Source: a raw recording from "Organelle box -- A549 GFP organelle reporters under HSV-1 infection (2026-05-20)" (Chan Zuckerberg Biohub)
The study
Live A549 human lung adenocarcinoma cells, each well carrying one GFP-tagged organelle marker, are filmed uninfected or infected with mCherry-tagged herpes simplex virus 1 (HSV-1) at MOI 3, on a spinning-disk confocal.

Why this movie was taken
It is one of 9 uninfected control fields (well A2) for the GOLGA2 marker; 16 infected fields (well B2) share its layout and fixed contrast. The collection lets organelles be compared with and without infection; nobody chose this field for what it shows. Top left: GFP-GOLGA2 (Golgi apparatus), a maximum projection that may not span the cells' whole depth. Top right: label-free phase reconstructed from brightfield, one plane. Bottom left: the virus's mCherry channel, one plane; no virus was added here. Bottom right: Hoechst (DNA), one plane. Eight frames, at 0, 3, 6, 9, 12, 15, 18 and 21 h after virus was added to the infected wells; 0.349 µm per pixel. Fluorescence is reduced in size and shown with gamma 0.7; the brightest parts can saturate. There is no correction for bleaching, drift or focus. Cells can move, divide or detach unseen between frames. Fields of one well may overlap and are not independent replicates.

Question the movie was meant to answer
In uninfected cells, do the Golgi marker, nuclei, cell outlines and cell number change over 21 h, and if so, how?

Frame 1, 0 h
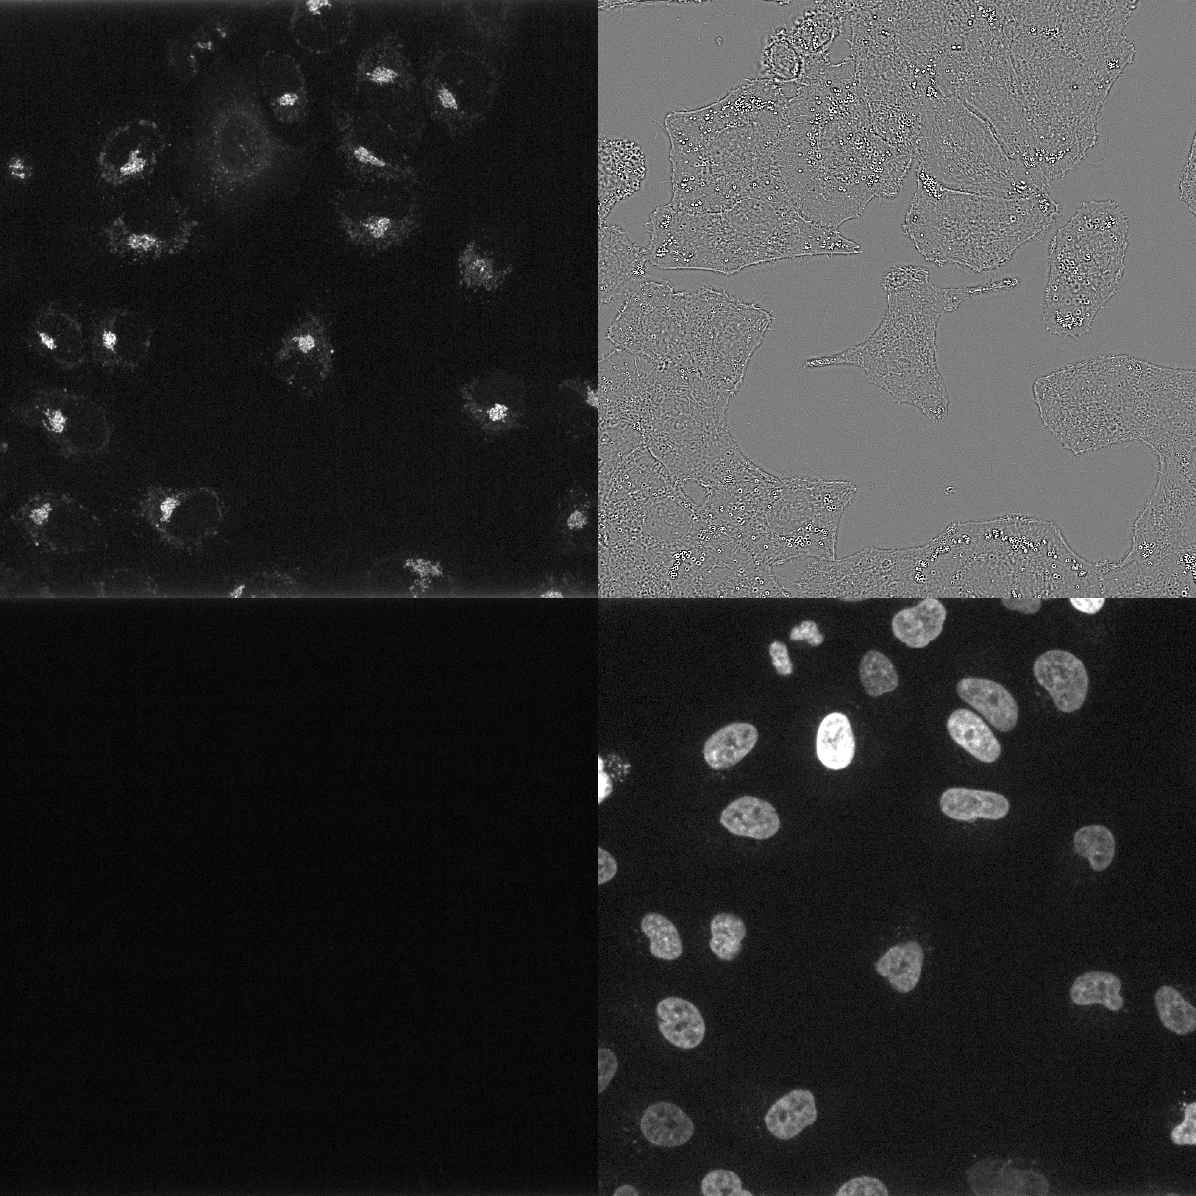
A549 cells, a lung adenocarcinoma line, spread as epithelial sheets and still crawl and divide where there is room. GOLGA2 (GM130) is a matrix protein of the cis-Golgi, where cargo arrives from the ER. In other work it helps tether incoming vesicles and link Golgi stacks into a ribbon, which microtubules gather near the centrosome. Mitosis normally disperses that ribbon and the daughters rebuild it, whereas HSV-1 can fragment it while using Golgi-related membranes to assemble virions. These virus-free cells show how much the Golgi changes through growth, movement and division alone.

Most cells now hold GOLGA2 in one compact cluster beside the nucleus, with fainter puncta around it, so their Golgi is largely assembled. One whole cell, and a second cut off by the top edge, have mostly diffuse signal with an unusually Hoechst-bright nucleus; the cause is unclear. Near the top, two rounded, adjoining cells have small, compact nuclei and scattered GOLGA2 puncta, probably daughters just out of mitosis and rebuilding their Golgi. At the left edge, a granular cell with Hoechst speckles beside a very bright nucleus may be stressed, but a compact GOLGA2 cluster lies with it, so its Golgi is probably intact. Elsewhere nuclei are in interphase, oval or indented. The sheet surrounds open substrate, about a third of the field, where one cell extends thin processes and may be migrating. The mCherry channel is empty, as expected without virus.

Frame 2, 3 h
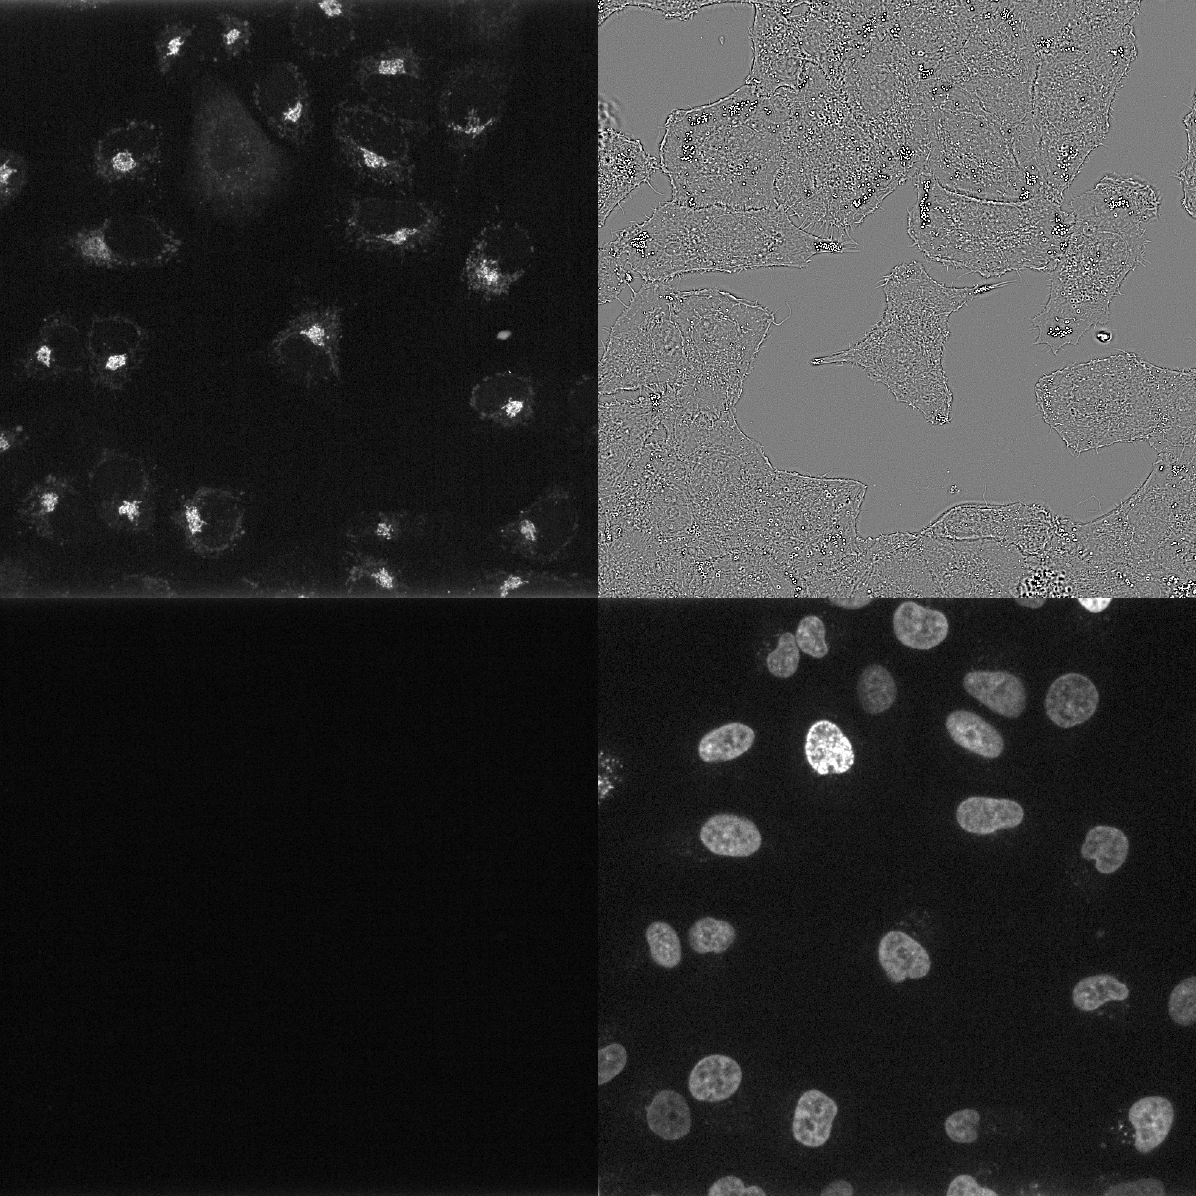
The two small cells near the top have finished leaving mitosis. Their nuclei have enlarged and dimmed as chromatin decondensed, the cells have flattened, and each now gathers GOLGA2 into a compact cluster. This supports the earlier reading that they were daughters, and shows that a Golgi can reassemble here within 3 h, probably as microtubules draw fragments toward each centrosome.

The diffuse-GOLGA2 cell does the opposite: it still has no Golgi cluster, and its bright chromatin has become coarsely clumped. That resembles prophase, but its Golgi was already diffuse at 0 h, longer than a normal mitotic entry would explain; a delayed or failing cell is equally possible.

Most other cells keep one juxtanuclear cluster. In one large-nucleus cell at the upper right, however, the nucleus has rounded and the compact Golgi has stretched into a broken arc, as happens in S and G2 in RPE1 cells (PMC7290758), so it may be preparing to divide. The sheet's margins have spread, cutting open substrate from about 34% to 27% of the field. The isolated cell has broadened but barely moved, so it is probing the substrate rather than clearly migrating. Beside the narrow cell to its right, a small refractile body with GOLGA2-channel signal has appeared, perhaps a shed fragment. The mCherry channel remains empty.

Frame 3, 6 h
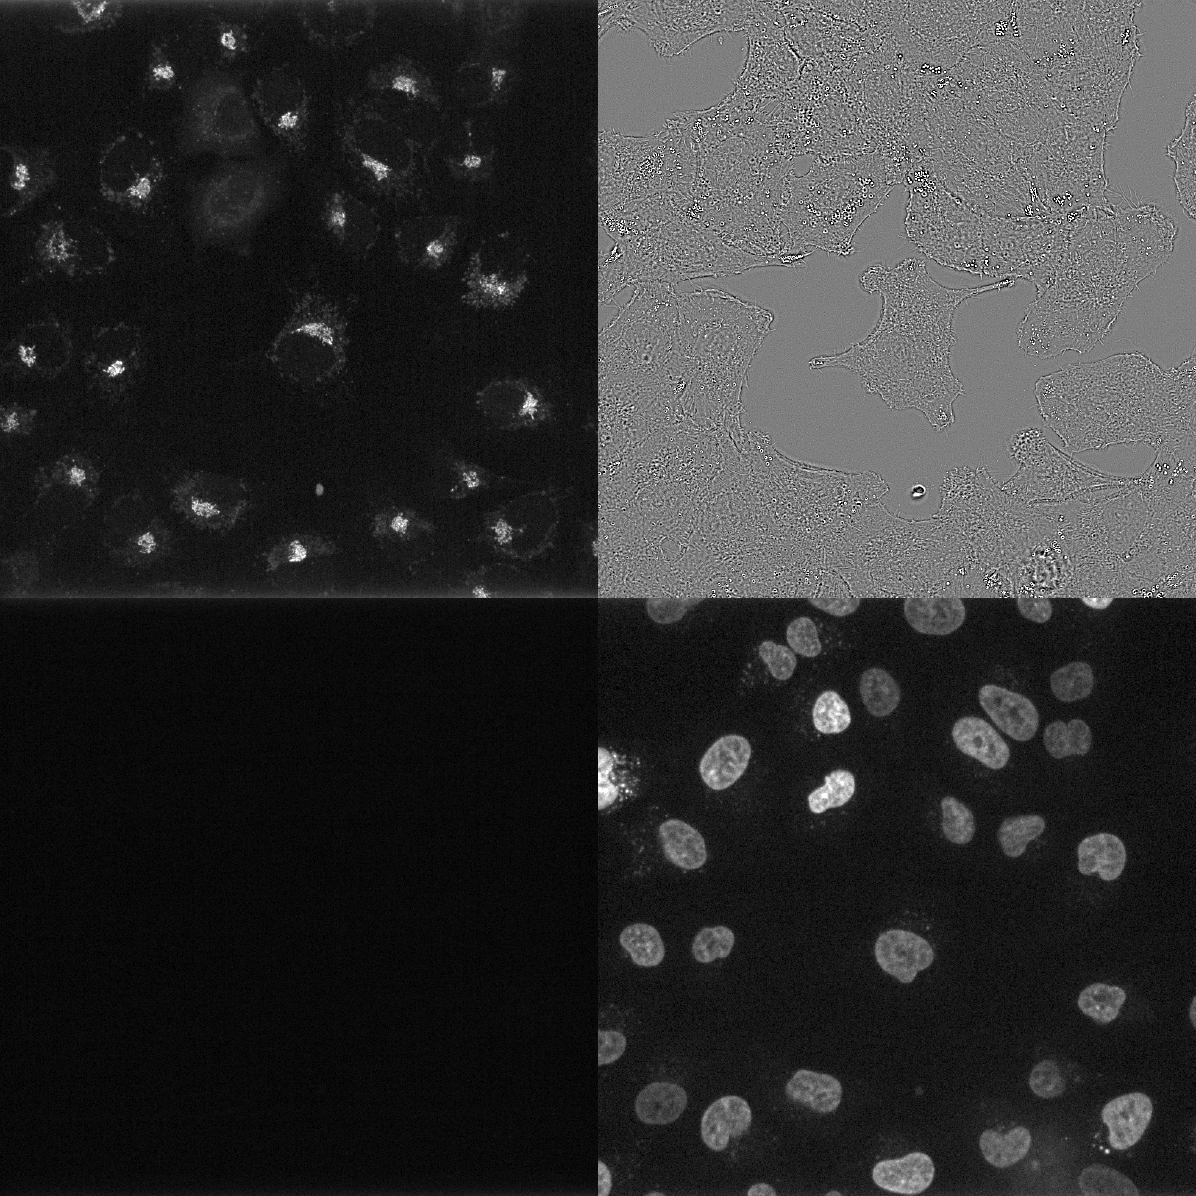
Three cells divided in this interval, so proliferation, not just crawling, is reshaping the sheet. The diffuse-GOLGA2 cell is replaced by two smaller, Hoechst-bright nuclei, so it completed chromosome segregation; its clumped chromatin was probably prophase, and the failing-cell reading was wrong. Yet both daughters still show diffuse GOLGA2 without a cluster. The two other new pairs, one beside the open substrate and one in the upper right, already each carry a compact Golgi. The upper-right pair replaces the cell whose Golgi had stretched into an arc by 3 h, so that arc preceded division. In the diffuse lineage the scattered state preceded and outlasted mitosis, and mitosis alone does not explain it. This lineage may express a poorly targeted tag or mainly background signal, though slow reassembly remains possible.

The granular cell at the left edge now shows more of its large, lobed, bright nucleus and keeps the compact GOLGA2 cluster it had at 0 h, so imminent death is unlikely. The isolated cell stays put while its Golgi spreads into an arc along the nucleus, as its nucleus enlarges. The refractile body has drifted away, fitting loose debris.

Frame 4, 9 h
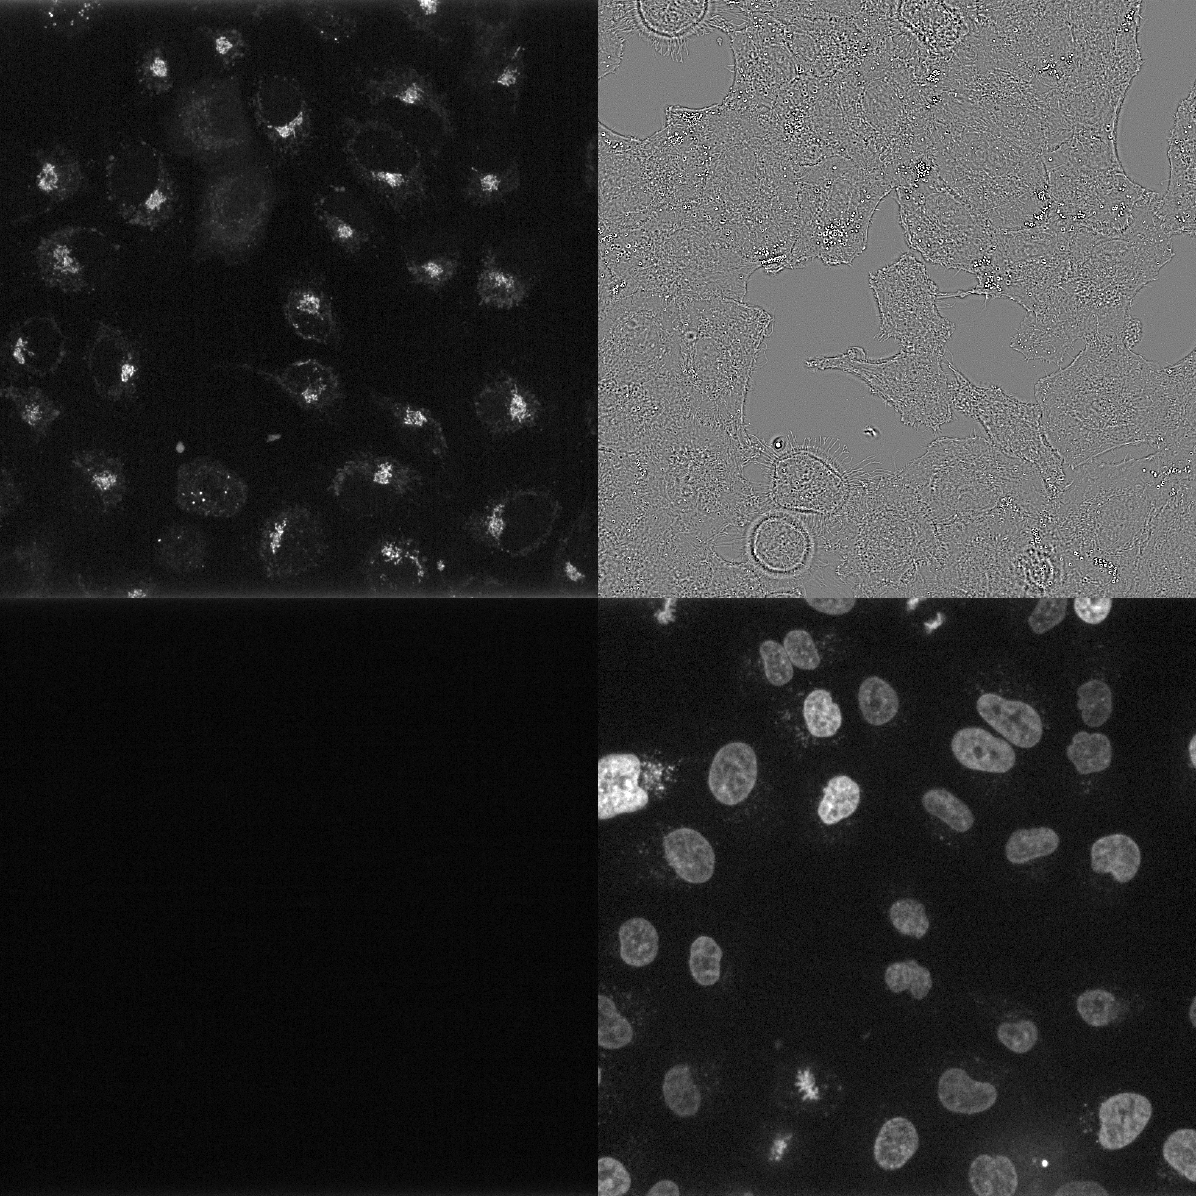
Proliferation continues, now with cells caught in mitosis. Beside the open substrate, two neighbours have rounded up with chromatin condensed into spiky masses, probably prometaphase or metaphase. Their GOLGA2 clusters have dispersed into haze with a few bright puncta, the normal mitotic disassembly that lets Golgi be shared between daughters. At the top edge, another cell has condensed chromatin, and a separated pair of chromatin masses looks like anaphase.

The isolated cell has also divided: its single nucleus has become two smaller ones, each with a compact Golgi. Its larger nucleus and arc-shaped Golgi at 6 h therefore probably reflected G2 rather than migration alone. Its daughters now spread across the gap toward the sheet.

The diffuse-GOLGA2 daughters still lack clusters although the isolated cell's daughters formed theirs within 3 h. Slow reassembly is now less likely than poor tagging or background. The left-edge cell and its GOLGA2 cluster shifted inward together, supporting a surviving cell with its own Golgi. The mCherry channel remains empty.

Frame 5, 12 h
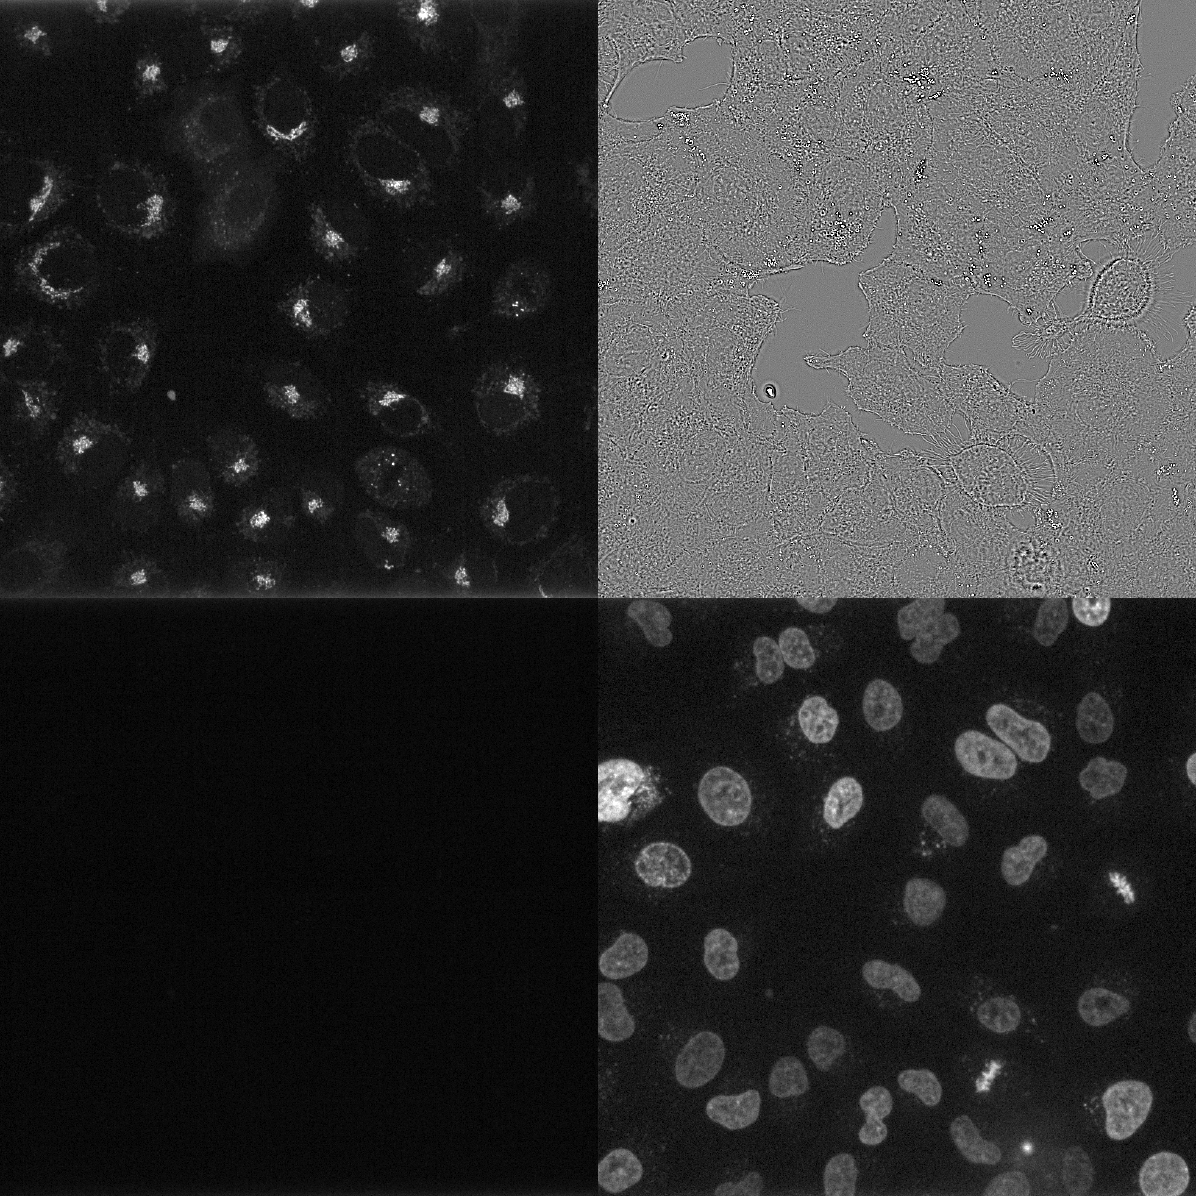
Proliferation continues, and two complete mitotic Golgi cycles can now be followed. The two rounded neighbours beside the open substrate have divided: four small, decondensed nuclei lie there, each with its own compact GOLGA2 cluster. Dispersal at 9 h was therefore reversible, with reassembly inside 3 h. Their daughters flattened into the sheet and, with the isolated cell's spreading daughters, narrowed the gap.

Two other cells have meanwhile rounded up with chromosomes on a metaphase plate. Their clusters, intact at 9 h, are now haze with a few puncta. On the left, another nucleus has coarsened, rim-concentrated chromatin while its Golgi has stretched into an arc around it, probably the G2–prophase loosening of the ribbon.

At the top, a dim, multilobed nuclear mass lies where the presumed anaphase was; it could be overlapping daughters or one nucleus after failed segregation, so a normal division is unproven. The diffuse-GOLGA2 daughters still lack a cluster at least 6 h after dividing, further favouring poor tagging or background.

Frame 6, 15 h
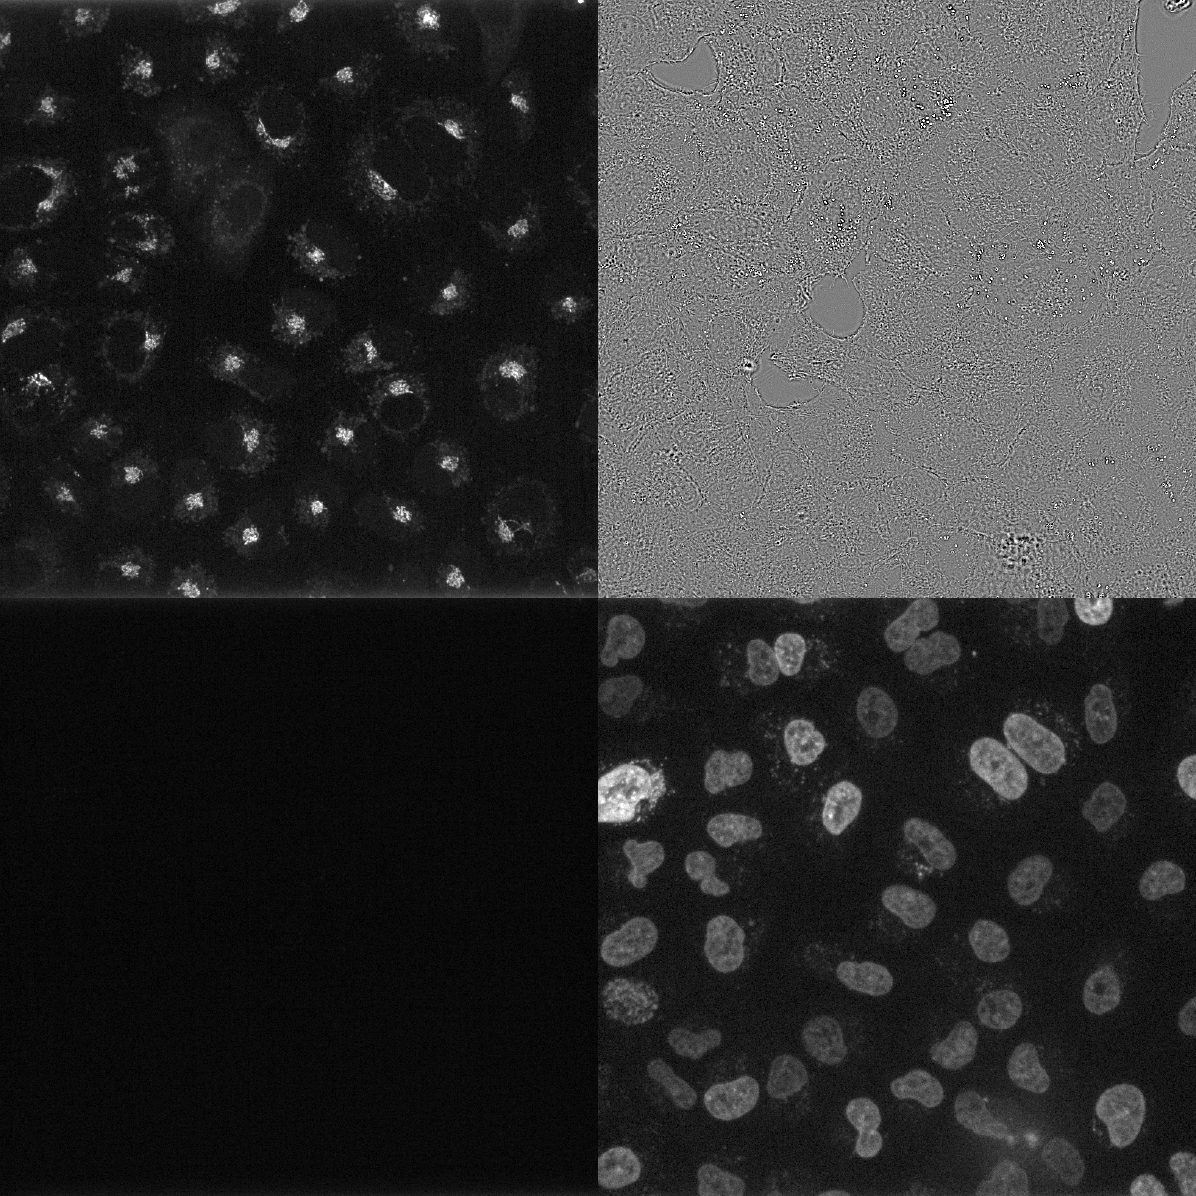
The G2–prophase reading from 12 h holds: the cell with rim-concentrated chromatin and an arc-shaped Golgi has divided, and so has its large-nucleus neighbour. Four smaller, irregular nuclei replace their two, each beside its own GOLGA2 signal. The upper two Golgi are still loose and fragmented, probably caught mid-reassembly. The lower metaphase cell has yielded two interphase nuclei with compact clusters. The right-hand plate is gone too, though its daughters are harder to pair. Below, another nucleus now has coarsely clumped chromatin and a broken-up Golgi, probably prophase.

The multilobed mass at the top has resolved into two nuclei with Golgi on opposite sides, so overlapping daughters now fit better than failed segregation, although cytokinesis is unproven.

The added cells and their spreading have reduced the central open substrate to two small holes. The diffuse-GOLGA2 daughters still lack clusters at least 9 h after division, so their state looks stable. The mCherry channel remains empty.

